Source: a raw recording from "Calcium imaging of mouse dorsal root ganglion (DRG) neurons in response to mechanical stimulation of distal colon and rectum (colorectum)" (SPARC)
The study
The authors remove mouse colorectum with its spinal nerves and dorsal root ganglia (DRGs) still attached, keep them in warm Krebs solution, and image whole ganglia while stimulating the colorectum mechanically and then with chemicals. The aim is to characterise the chemosensitivity of colorectal afferents and map where they lie in thoracolumbar and lumbosacral DRGs.

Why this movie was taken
It is one of many recordings, across animals, spinal levels and stimuli. It shows the L1 DRG of mouse 20200612 (female, 20.1 weeks, zymosan group). VGLUT2 sensory neurons express the calcium sensor GCaMP6f (brighter when calcium rises); widefield. The stimulus, read from the file name, is probably graded colorectal distension (steps from 15 to 60 mmHg); onset times are not recorded. Only a small share of the neurons serve the colon. Top: fluorescence as deposited, reduced in size. Bottom: same field, aligned, each spot's rise over baseline relative to its surroundings (black none, white 4%), lightly smoothed; it hides field-wide changes, and movement, focus shifts, debris or dust can light it up. 175 frames, 0 to 34.8 s, one in 12 of 2100 kept, so brief events can be missed. Scale not recorded.

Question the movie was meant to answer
Do any neurons in this ganglion change their calcium signal during the recording, and if so where and when? It was not chosen for its content and may be uneventful.

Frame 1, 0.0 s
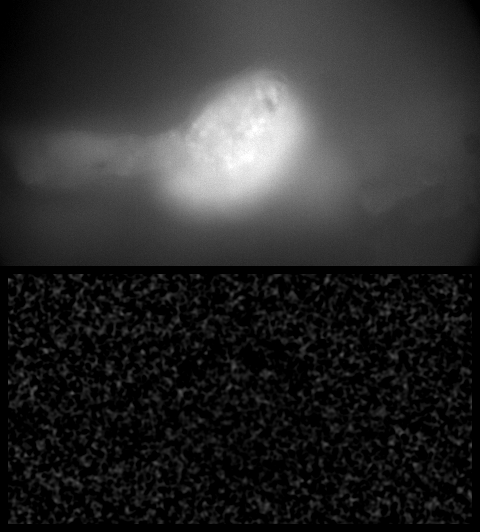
The ganglion is at rest, with no neuron standing out as active. This L1 DRG is the bright oval body, packed with the somata of VGLUT2 (glutamatergic) sensory neurons. The paler bundle leaving one side carries their axons, though the frame doesn't show whether it is spinal nerve or dorsal root. Each neuron sends one axon branch to the periphery and one to the spinal cord. The few that serve the colorectum at this level are known to reach it largely through the lumbar splanchnic nerves. Stretch of the gut wall opens mechanosensitive channels in their endings, and spikes travel inward and can invade the soma. There, voltage-gated calcium channels open and GCaMP6f brightens.

The probable distension steps would test which somata respond and at what pressure; zymosan treatment, used elsewhere to produce visceral hypersensitivity, may have lowered thresholds.

Resting GCaMP6f already makes the ganglion glow, so brightness alone doesn't mean firing. Grainy, soma-like spots resolve in its upper and middle part, while the lower side blurs into out-of-focus light, where single-cell responses would be harder to detect. The rise map holds only faint speckle, no stronger over the ganglion than outside it, consistent with noise.

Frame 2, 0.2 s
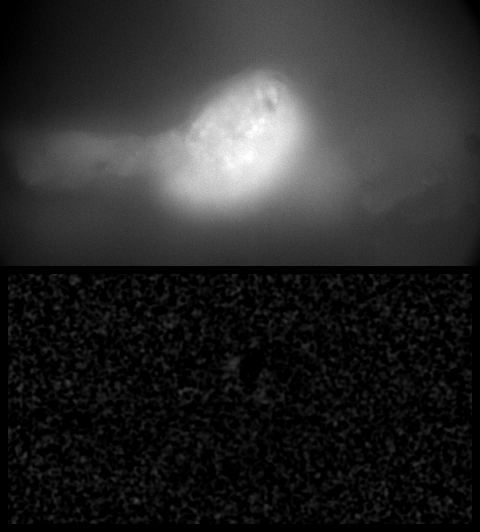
No neuron has clearly switched on: the ganglion's somata look unchanged in the raw fluorescence, and nothing soma-sized brightens above the speckle. The rise map does now pick out the upper part of the ganglion, where a dark patch (a fall relative to its surroundings) has faint haze along its flanks. That patch is wider than the grainy, soma-like spots and pairs a loss with adjacent weak gains, so it is more probably a slight shift or refocusing of the tissue, or the surround comparison itself, than calcium entering cells.

A spiking neuron should instead show a compact, soma-shaped rise. GCaMP6f reports spikes within tens to hundreds of milliseconds and decays over a longer time, so a strong burst beginning in this interval could already be showing. Sparse firing could still be lost in the widefield glow. This is therefore still a baseline, with no sign yet of a distension response.

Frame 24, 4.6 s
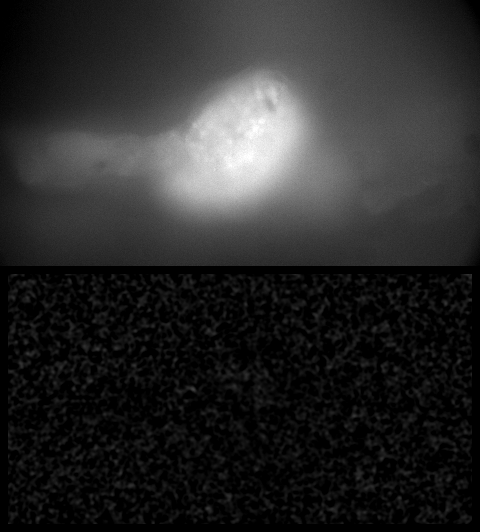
The ganglion's neurons stay at baseline: no soma shows a compact calcium rise that builds and persists, and the grainy pattern of cell bodies in the raw fluorescence is unchanged. The whole ganglion also holds still over these seconds, so nothing yet shows the gut pulling on it through the attached nerves. The dark patch and its faint flanks in the upper ganglion fluctuate in place and are nearly gone by 4.6 s. Because gain and loss stay paired at one site while the rest of the tissue is steady, something local, such as loose tissue over that spot, is a likelier cause than a firing neuron, although weak activity can't be excluded.

The thin arc that recurs where the axon bundle leaves isn't a cell. A similar ring lies at the same place in the field over a different ganglion, as dust on the optics would.

If distension had begun, no responsive neuron is evident here. Since few L1 neurons serve the colorectum, that silence could mean no stimulus yet, subthreshold pressure, or responders lying out of focus.

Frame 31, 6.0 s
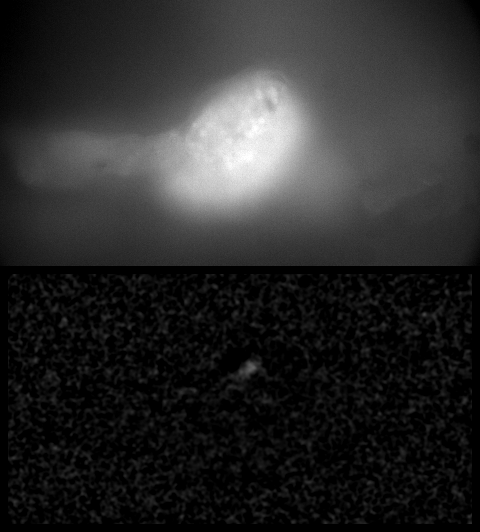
The upper ganglion now shows its strongest local gain so far, but local movement more probably explains it than a firing neuron. The patch brightens from about 5.6 to 6.0 s, a pace GCaMP6f could follow in a spiking soma. Yet it is an oblique smear wider than the soma-like spots, with a fall beside it toward the ganglion's edge. Around 5.0 s a weaker gain here had its loss on the opposite flank, just as the whole ganglion jogged slightly and then settled a little toward its upper end. That jog is far smaller than a cell, but it shows that the tissue has begun to be disturbed.

In the raw fluorescence no soma clearly lights up, while the cell bodies near the upper end look slightly crisper, favouring a small focus change there.

One or a few neurons firing out of focus could also give a blurred rise, and the surround comparison would darken their neighbourhood. Growth in place followed by slow GCaMP6f decay would favour calcium; reversal with tissue movement would favour a mechanical cause.

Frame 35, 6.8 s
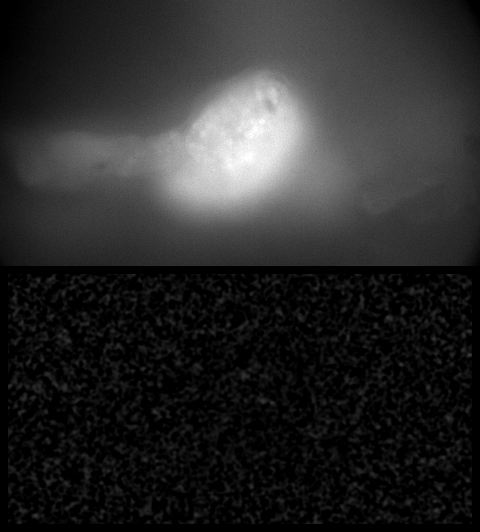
The whole ganglion starts to slide toward its blurred lower side just after 6.0 s, and the first distension step is probably what pulls it. It moves as one piece with the tissue beyond it, by roughly 0.4% of its length. Similar slides mark the pressure steps in other distension recordings from this preparation, and not in the shear recordings I compared. A related preparation used 5 s steps of 15, 30, 45 and 60 mmHg (PMC6513768), so this would be the 15 mmHg step.

No neuron joins it with a clear calcium rise. The upper gain holds in place to about 6.2 s, weakens by 6.4 s, is faint at 6.6 s and is essentially gone at 6.8 s. GCaMP6f in DRG somata usually takes one to two seconds to return to baseline (PMC6513768), so this fall is quick for a strong burst, though not for a single spike. The neighbouring loss fades with the gain as the ganglion moves, which favours a mechanical cause.

A pair of tiny, weak gains remains near the bright cell bodies in mid-ganglion at 6.6 and 6.8 s, barely above the speckle, too little to call a responding neuron.

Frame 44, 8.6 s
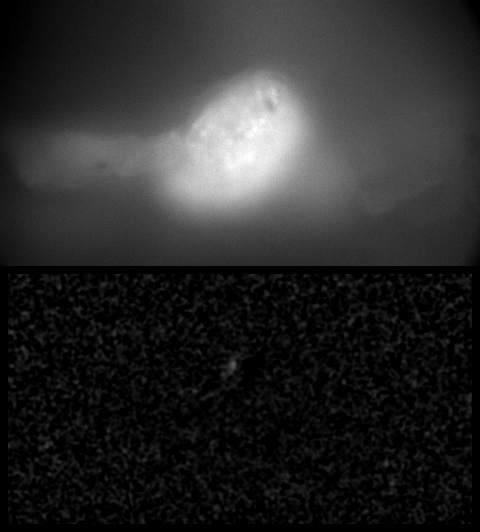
The upper ganglion becomes active again in the rise map after a quiet stretch, about 2.4 s into the probable first distension step, but it is doubtful that a neuron is firing. The ganglion itself holds its displaced position throughout, as it would under steady pressure, and its focus doesn't visibly change. Nothing rises above the speckle from 7.2 to 8.0 s, and the tiny mid-ganglion pair is gone, so it was probably noise. A small gain then appears by 8.4 s on the flank nearer the axon bundle and is slightly stronger at 8.6 s.

Its onset within about 0.4 s is compatible with calcium entering a soma during a short burst. Yet it trails off obliquely, a broader loss lies beside it toward the ganglion's middle, and no cell body visibly brightens in the raw fluorescence. The same pair of sites alternates in time with tissue pulsing when the gut lining of this mouse is perfused, so loose tissue shifting over that spot is more likely than a neuron.

The gain is only around 1 to 2%, although widefield glow from neighbouring neurons would dilute a real response.

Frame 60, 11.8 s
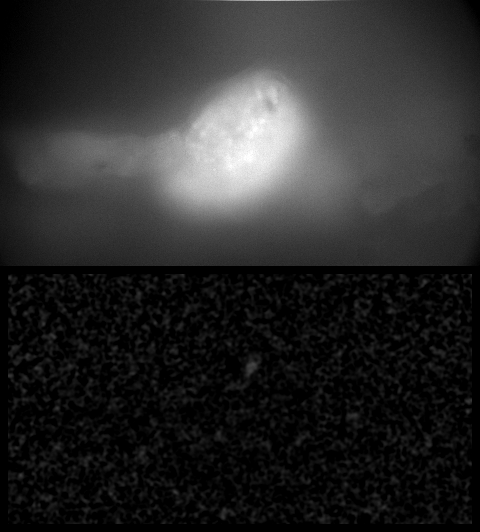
The ganglion slides back between 10.6 and 11.2 s, which probably marks the end of the first distension step after about 4.5 s, and no neuron answers either the hold or the release. The gain on the upper flank nearer the axon bundle holds to about 9.2 s, weakens through 10.2 s and is essentially gone by 10.8 s. Staying in place and fading over roughly 1.5 s would suit GCaMP6f decay in a soma after a short burst, so that phase alone could pass for calcium.

As the ganglion moves back, however, a faint gain flickers farther into the upper ganglion and is clear by 11.8 s, close to where the loss lay at 8.6 s, while the former gain site is now dark. Two neighbouring neurons firing in turn could mimic this, since the surround comparison darkens cells beside a real rise. The swap coming with the release, the oblique shape of the new patch and the lack of a brightening soma in the raw fluorescence favour a mechanical cause. There is still no convincing distension response.

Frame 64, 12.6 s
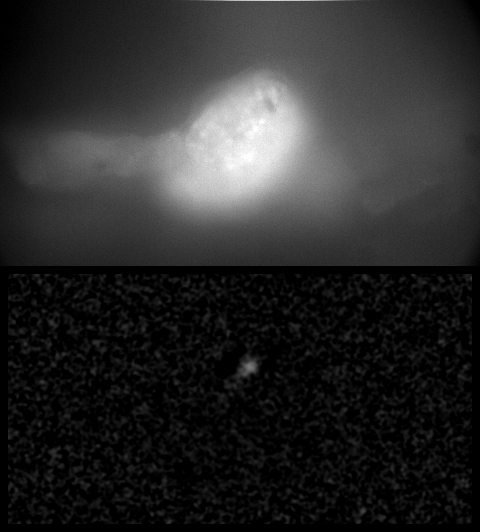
The upper ganglion strengthens its local gain in place, making this a better candidate for a calcium rise than the faint patch at 11.8 s, though refocusing still seems more likely. The signal changes little through 12.2 s, then brightens and rounds up by 12.4 and 12.6 s. A neuron beginning or accelerating its firing could load GCaMP6f this fast, and the compact core is closer to a soma than the earlier smears.

Against that, the gain keeps an oblique tail and the loss beside it, toward the axon-bundle flank, deepens and widens, much as at 6.0 s. The cell bodies of the upper and middle ganglion also look slightly crisper in the raw fluorescence, again as at 6.0 s, suggesting that the tissue has returned toward a similar focus. No single soma clearly lights up there.

The rest of the ganglion shows no comparable rise, so a distension response remains unproven.

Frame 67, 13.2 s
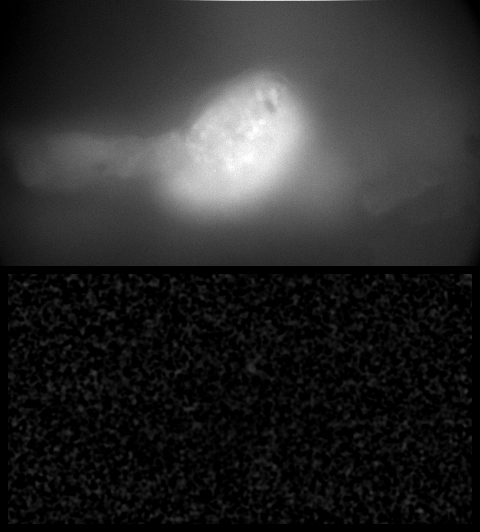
The whole ganglion slides toward its lower side again, from 12.6 to 13.2 s and farther than the first time, so the second distension step, nominally 30 mmHg, has probably begun. That is about 6.5 s after the first slide, a spacing a timed stimulus would give. Larger pressure should stretch the colorectum more and pull its nerves harder, which fits the larger displacement.

No soma lights up with the step. The upper gain holds at 12.8 s, shrinks by 13.0 s and is barely above the speckle at 13.2 s, so nearly all of it is lost within about 0.4 s, while the tissue is moving. GCaMP6f could follow a brief transient that quickly, but DRG somata usually need one to two seconds to return to baseline (PMC6513768), so this collapse is too abrupt for a neuron that had been loading with calcium for over a second.

The loss on the axon-bundle flank vanishes with the gain, repeating what happened at the first step. A neuron that fires only as pressure rises remains possible but less likely.

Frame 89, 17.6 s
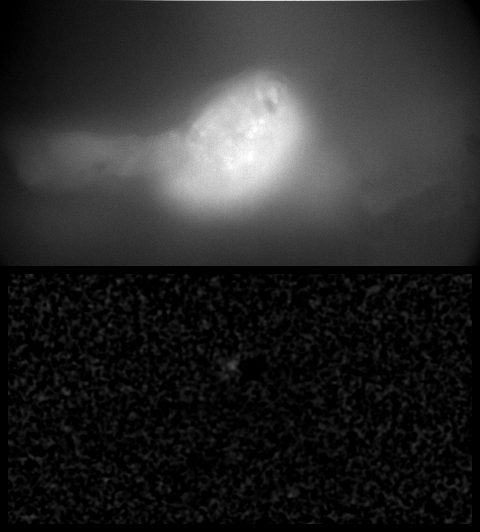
The ganglion holds its displaced position until 17.2 s and then slides back by 17.6 s, which probably marks the end of the second distension step, with no clearly focused neuron responding to the pressure. In the upper ganglion the inner gain returns by 14.0 s, fades through 15.4 s and is lost in the speckle by 16.2 s. At the release the bundle-side flank brightens instead, beside a broad loss where the inner gain had been, much as at 8.6 s. No soma there clearly lights up in the raw fluorescence, so a mechanical cause remains likeliest.

A broad gain in the blurred lower ganglion is new and harder to explain by movement. It builds from about 14.4 s, peaks near 15.2 s at 0.5 to 0.8%, and fades by 18 s, while the ganglion neither moves nor visibly refocuses. A neuron firing below focus, probably a second or two after the pressure rose, could produce that diffuse rise and slow decay. Its patch is about twice as wide as the sharp somata, as blur would make it, but something drifting over the tissue could look the same, and it didn't appear in the first step.

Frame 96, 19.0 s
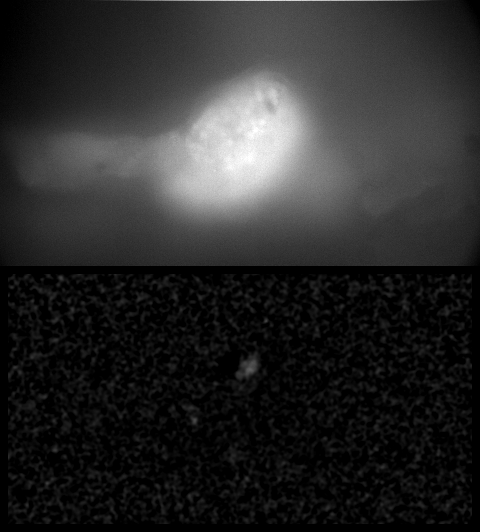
A single neuron at the ganglion's margin, where the axon bundle joins, probably fires a brief burst or even one spike at 18.0 s. A compact, soma-sized spot jumps by about 1.5% between two kept frames, falls to roughly half within 0.4 s and is near baseline by 18.8 s, as GCaMP6f would after sparse spiking. The ganglion is still at that moment, with no paired loss beside the spot, so movement doesn't explain it. It comes about half a second after the second pressure step seems to end, so it could be a response to release or spontaneous firing. The same site flickers in another distension recording of this ganglion without following the steps, which favours spontaneous firing.

At 19.0 s the spot brightens again just as the whole ganglion starts to slide farther than before, probably the third step, nominally 45 mmHg. One more spike at pressure onset is possible, but this time movement could contribute.

The upper ganglion swaps again: its bundle-side gain fades by 18.6 s and a lobed inner patch jumps up at 19.0 s with the slide, as at the earlier steps, so that pair is more probably mechanical.

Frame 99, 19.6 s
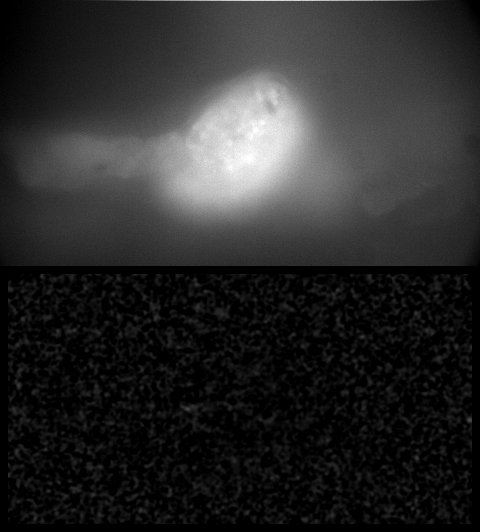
The ganglion completes its largest slide so far by 19.2 s and then holds, as expected if the colorectum is now under a steady third pressure step, and its neurons fall quiet again. The small spot where the axon bundle joins is still up at 19.2 s and is lost by 19.6 s. That second, slightly weaker pulse about a second after the one at 18.0 s suits the same neuron firing once more as pressure rose, although the tissue was moving at the time. It doesn't keep firing through the hold, so a sustained distension response isn't shown.

The faint streak left beside it is a different thing: it appears when the ganglion shifts and fits dust on the optics.

The upper patch peaks at 19.2 s, dims by 19.4 s and is lost in the speckle at 19.6 s, along with its dark bundle-side flank. The strongest inner gains have now come near 6.2, 12.8 and 19.2 s, each at the start of a slide and each collapsing within about a second. Neurons that fire only while the gut wall is being stretched could keep that timing, but a gain paired with an equal loss better fits tissue shifting locally as the nerves are pulled.

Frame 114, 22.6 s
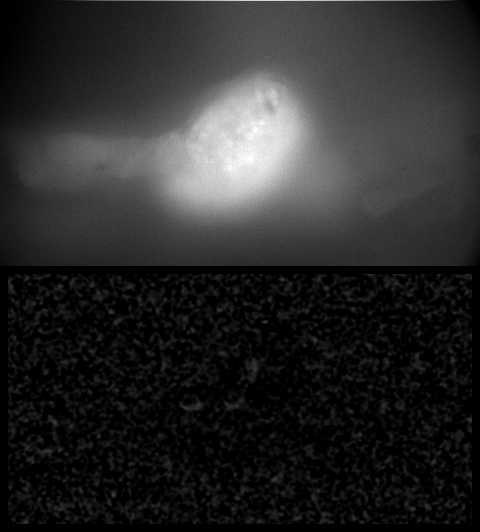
The ganglion's neurons show no convincing calcium response while the ganglion sits in its displaced position, probably through most of the third pressure step. A colonic afferent tuned to sustained stretch should fire during such a hold. Even so, colorectal afferents may give only a few spikes to a stimulus lasting seconds (PMC6513768), and with one frame in 12 kept a single spike could be missed.

The neuron where the axon bundle joins doesn't fire clearly again. The faint streak near it becomes a shallow arc by 22.6 s, with a similar arc in mid-ganglion. Both appeared only once the ganglion had shifted, curve the same way and match rings seen at the same places over another ganglion, so they are dust on the optics and not somata.

The inner gain in the upper ganglion flickers faintly at 20.6 s, then returns by 22.0 s and persists weakly at 22.6 s, with no soma brightening in the raw fluorescence. At 22.4 and 22.6 s the ganglion begins to dim by 1 to 2% together with the tissue-free field beside it, which can't be a fall in neuronal calcium.

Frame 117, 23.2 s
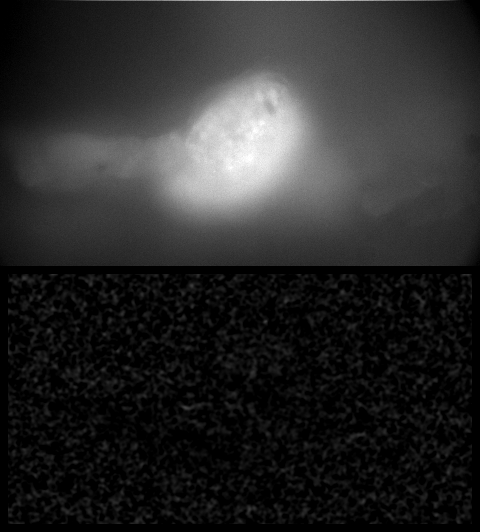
The ganglion's neurons give no calcium response here; the main event is a brief dimming that passes across the whole field. It reaches the tissue-free side first, at about 22.6 s, then takes about 3% off the ganglion at 22.8 s and dims the axon bundle at 23.0 s, before nearly everything recovers by 23.4 s. A change in calcium couldn't dim the background or travel across it in this order, so something passing through the light path, such as a bubble or floating fragment, is the likeliest cause. The blurred lower ganglion's broad darkening at 22.8 and 23.0 s belongs to it, as does the slight loss of sharpness in the cell bodies at 22.8 s.

The weak inner gain in the upper ganglion holds at 22.8 s, weakens at 23.0 s and is barely above the speckle at 23.2 s. The arcs in mid-ganglion and where the axon bundle joins remain at the positions set by the ganglion's shift, as dust would.

The ganglion keeps its displaced position throughout, so pressure was probably still on, and no neuron fired visibly to it.

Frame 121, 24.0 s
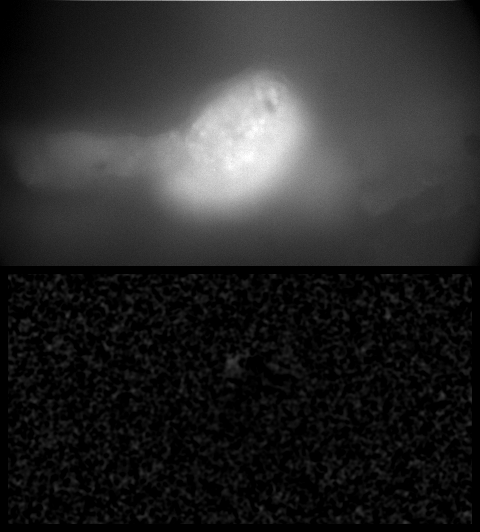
The ganglion slides back to near its resting position between 23.6 and 24.0 s, so the third pressure step has probably just ended after about 4.5 s. No neuron visibly fires at the release. The arcs where the axon bundle joins and in mid-ganglion vanish by 23.8 s, with the slide, as dust outlines should once the tissue lies near its usual place again.

The upper ganglion brightens on its axon-bundle flank as this happens. The gain is barely detectable at 23.6 s, clearer at 23.8 s and strongest at 24.0 s, a pace GCaMP6f could follow during a short burst. Yet it is weak and ragged, no soma clearly brightens in the raw fluorescence, and a broad loss opens beside it toward the inner ganglion, where the gain lay at 22.6 s. The same arrangement appeared at the release at 17.6 s, though also at 8.6 s, when the ganglion was still, so loose tissue shifting at that spot is a better explanation than a neuron that fires when stretch is removed. A distension response remains unproven.

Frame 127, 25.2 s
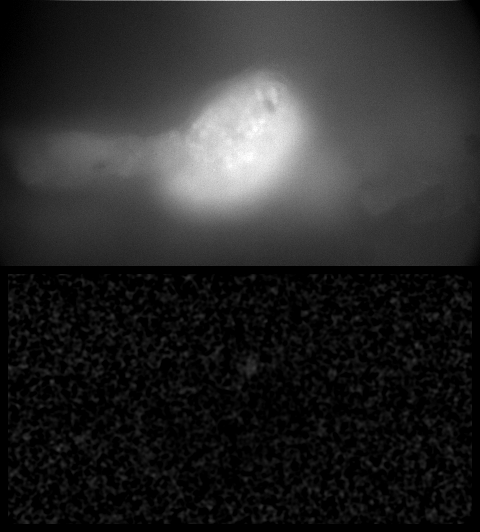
One neuron in mid-ganglion probably fires at 24.6 s. A compact, soma-sized spot there jumps by about 1.3%, dims to less than half by 24.8 s and is gone at 25.0 s, the shape of a short GCaMP6f transient after one or a few spikes. The ganglion isn't moving at that moment, and the spot has no paired loss. At the same place, a spot of the same size flashes repeatedly in a recording of this ganglion during fluid flow along the gut lining, which strongly favours a real cell, probably a colorectal afferent.

It fires about 0.8 s after the third pressure step seems to end, with the tissue back near rest. A single transient can't show whether release, the earlier stretch or nothing at all triggered it.

The upper ganglion's gain again moves inward across the tissue, which suits local shifting better than calcium in one neuron, because a firing soma stays put. The axon-bundle flank peaks around 24.2 s, shrinks but stays visible to 25.0 s, and by 25.2 s a faint, broader gain sits farther in, near the edge of the former loss.

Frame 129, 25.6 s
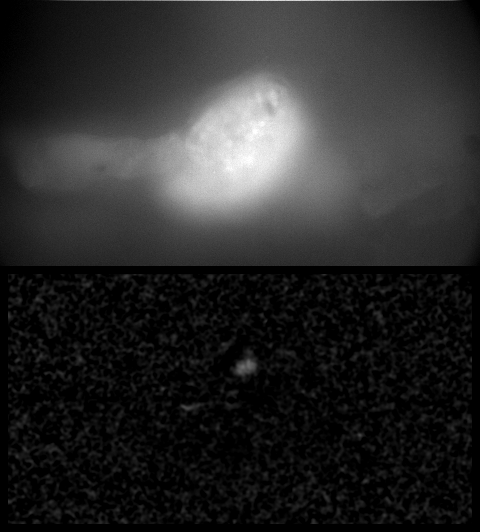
The whole ganglion jumps toward its lower side between 25.4 and 25.6 s, by about 1% of its length, the largest slide of the four so far. This is probably the fourth pressure step, nominally 60 mmHg. The slides have come roughly every 6.4 s and each has been larger than the last, as a graded stimulus would make them; perfusion or spontaneous gut contractions would be unlikely to do both.

The neurons should now be receiving their strongest, noxious stretch, yet no single soma clearly lights up. In the upper ganglion the faint patch of 25.2 s jumps by 25.4 s and holds at 25.6 s as a lobed cluster wider than one of the grainy somata, with a loss along its axon-bundle flank. A burst shared by neighbouring neurons could load GCaMP6f this fast, but the same patch has flared at each earlier step and fallen back quickly, so tissue shifting locally as the nerves are pulled is likelier. The cell bodies look softer at 25.6 s, as expected while the tissue is being jerked. The arc where the axon bundle joins reappears with the slide, as dust would.

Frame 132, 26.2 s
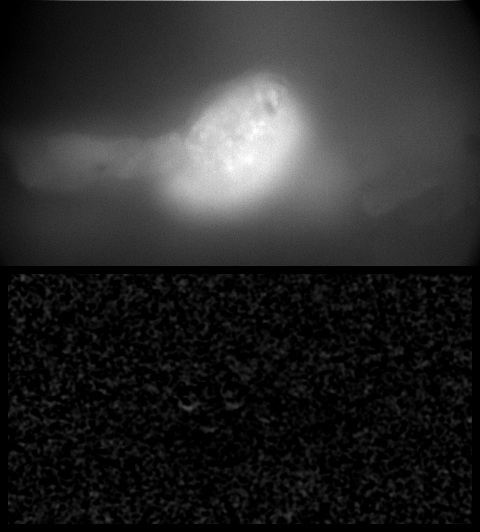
The ganglion settles slightly and then holds at its farthest displacement, so the strongest pressure step is probably on, but no soma shows a calcium rise that lasts into it. The upper inner patch dims by 25.8 s, is a faint haze at 26.0 s and is lost in the speckle at 26.2 s, about as fast as after the earlier slides. High- and low-threshold muscular afferents in lumbosacral ganglia respond at this pressure (PMC6513768); any here are silent, too brief for the kept frames or out of focus. A brief shared burst with fast GCaMP6f decay isn't excluded for the patch, but its paired loss and its return with each slide make movement likelier.

The arc where the axon bundle joins persists, a similar arc in mid-ganglion strengthens, and a fainter one appears between and below them. All curve the same way and stay as long as the ganglion stays displaced, and rings lie at matching places over a different ganglion. They are therefore fixed dust on the optics, not neurons, and their outlasting the patch says nothing about calcium.

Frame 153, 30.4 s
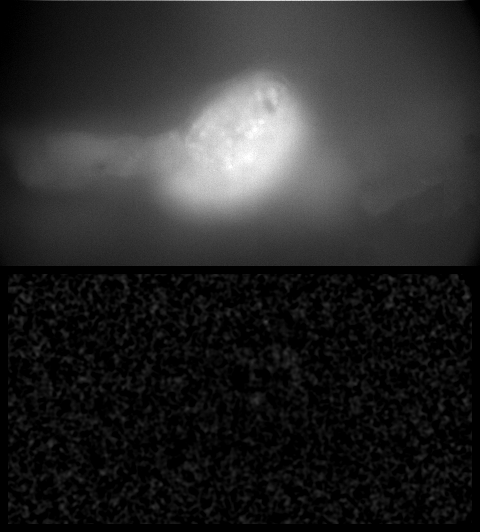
The ganglion stays at its farthest position until 30.2 s and slides back by 30.4 s, so the strongest pressure step probably lasted a little under 5 s, and no compact soma clearly fired during it. That is the most telling silence of the recording, because muscular afferents in other ganglia respond at such pressure (PMC6513768), often with only a few spikes.

The upper ganglion does hold a local gain for longer than in most earlier steps. The patch is present by 27.6 s, with a loss on its axon-bundle side, stays put through 29.6 s and fades to faint haze by 30.4 s. Two seconds in place would suit a sustained burst in a soma, but the paired loss and the patch's end with the release fit tissue held in a shifted position better.

The arcs in mid-ganglion and where the axon bundle joins persist through the hold and disappear with the slide. Some partly close around dark centres, which could suggest somata with GCaMP6f excluded from the nucleus, but they are dust rings outlined by the shift.

The cell bodies look crisp at 30.4 s as the tissue comes back to rest, with only faint haze and a weak mid-ganglion spot remaining.

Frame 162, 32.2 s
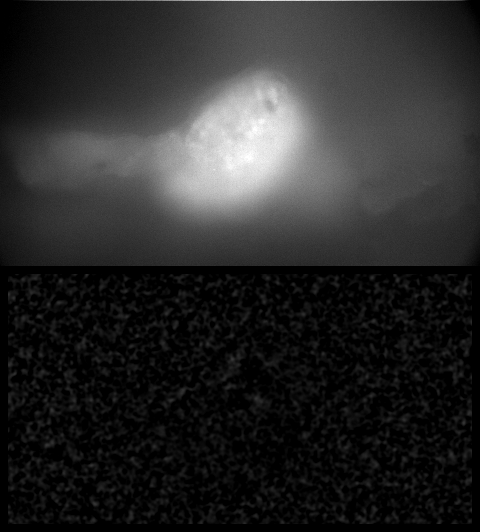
The ganglion rests near its unstretched position after the fourth slide back, and no neuron clearly fires in the quiet that follows. Its position is steady from about 31 s, so no pressure step is under way. The upper residual haze is gone by 30.8 s. A weak, ragged gain then appears on the axon-bundle flank at 31.6 s and strengthens slightly by 32.2 s, beside a broad inner loss. Similar flank gains came at 8.6, 17.6 and 24.0 s, and the pairing still suits loose tissue shifting there better than a neuron.

The mid-ganglion spot stays in about the same place, though faint around 31.0 s and more diffuse by the end. Weak, sustained activity in a neuron is possible, but a similar weak haze lay there in the opening seconds, when the ganglion was also undisplaced, and its strength partly follows the ganglion's position. It is also a little off the site of the cell that flashed at 24.6 s, and lacks that cell's sharp rise and decay. Uneven light or dust seen from this position is therefore at least as likely as calcium.

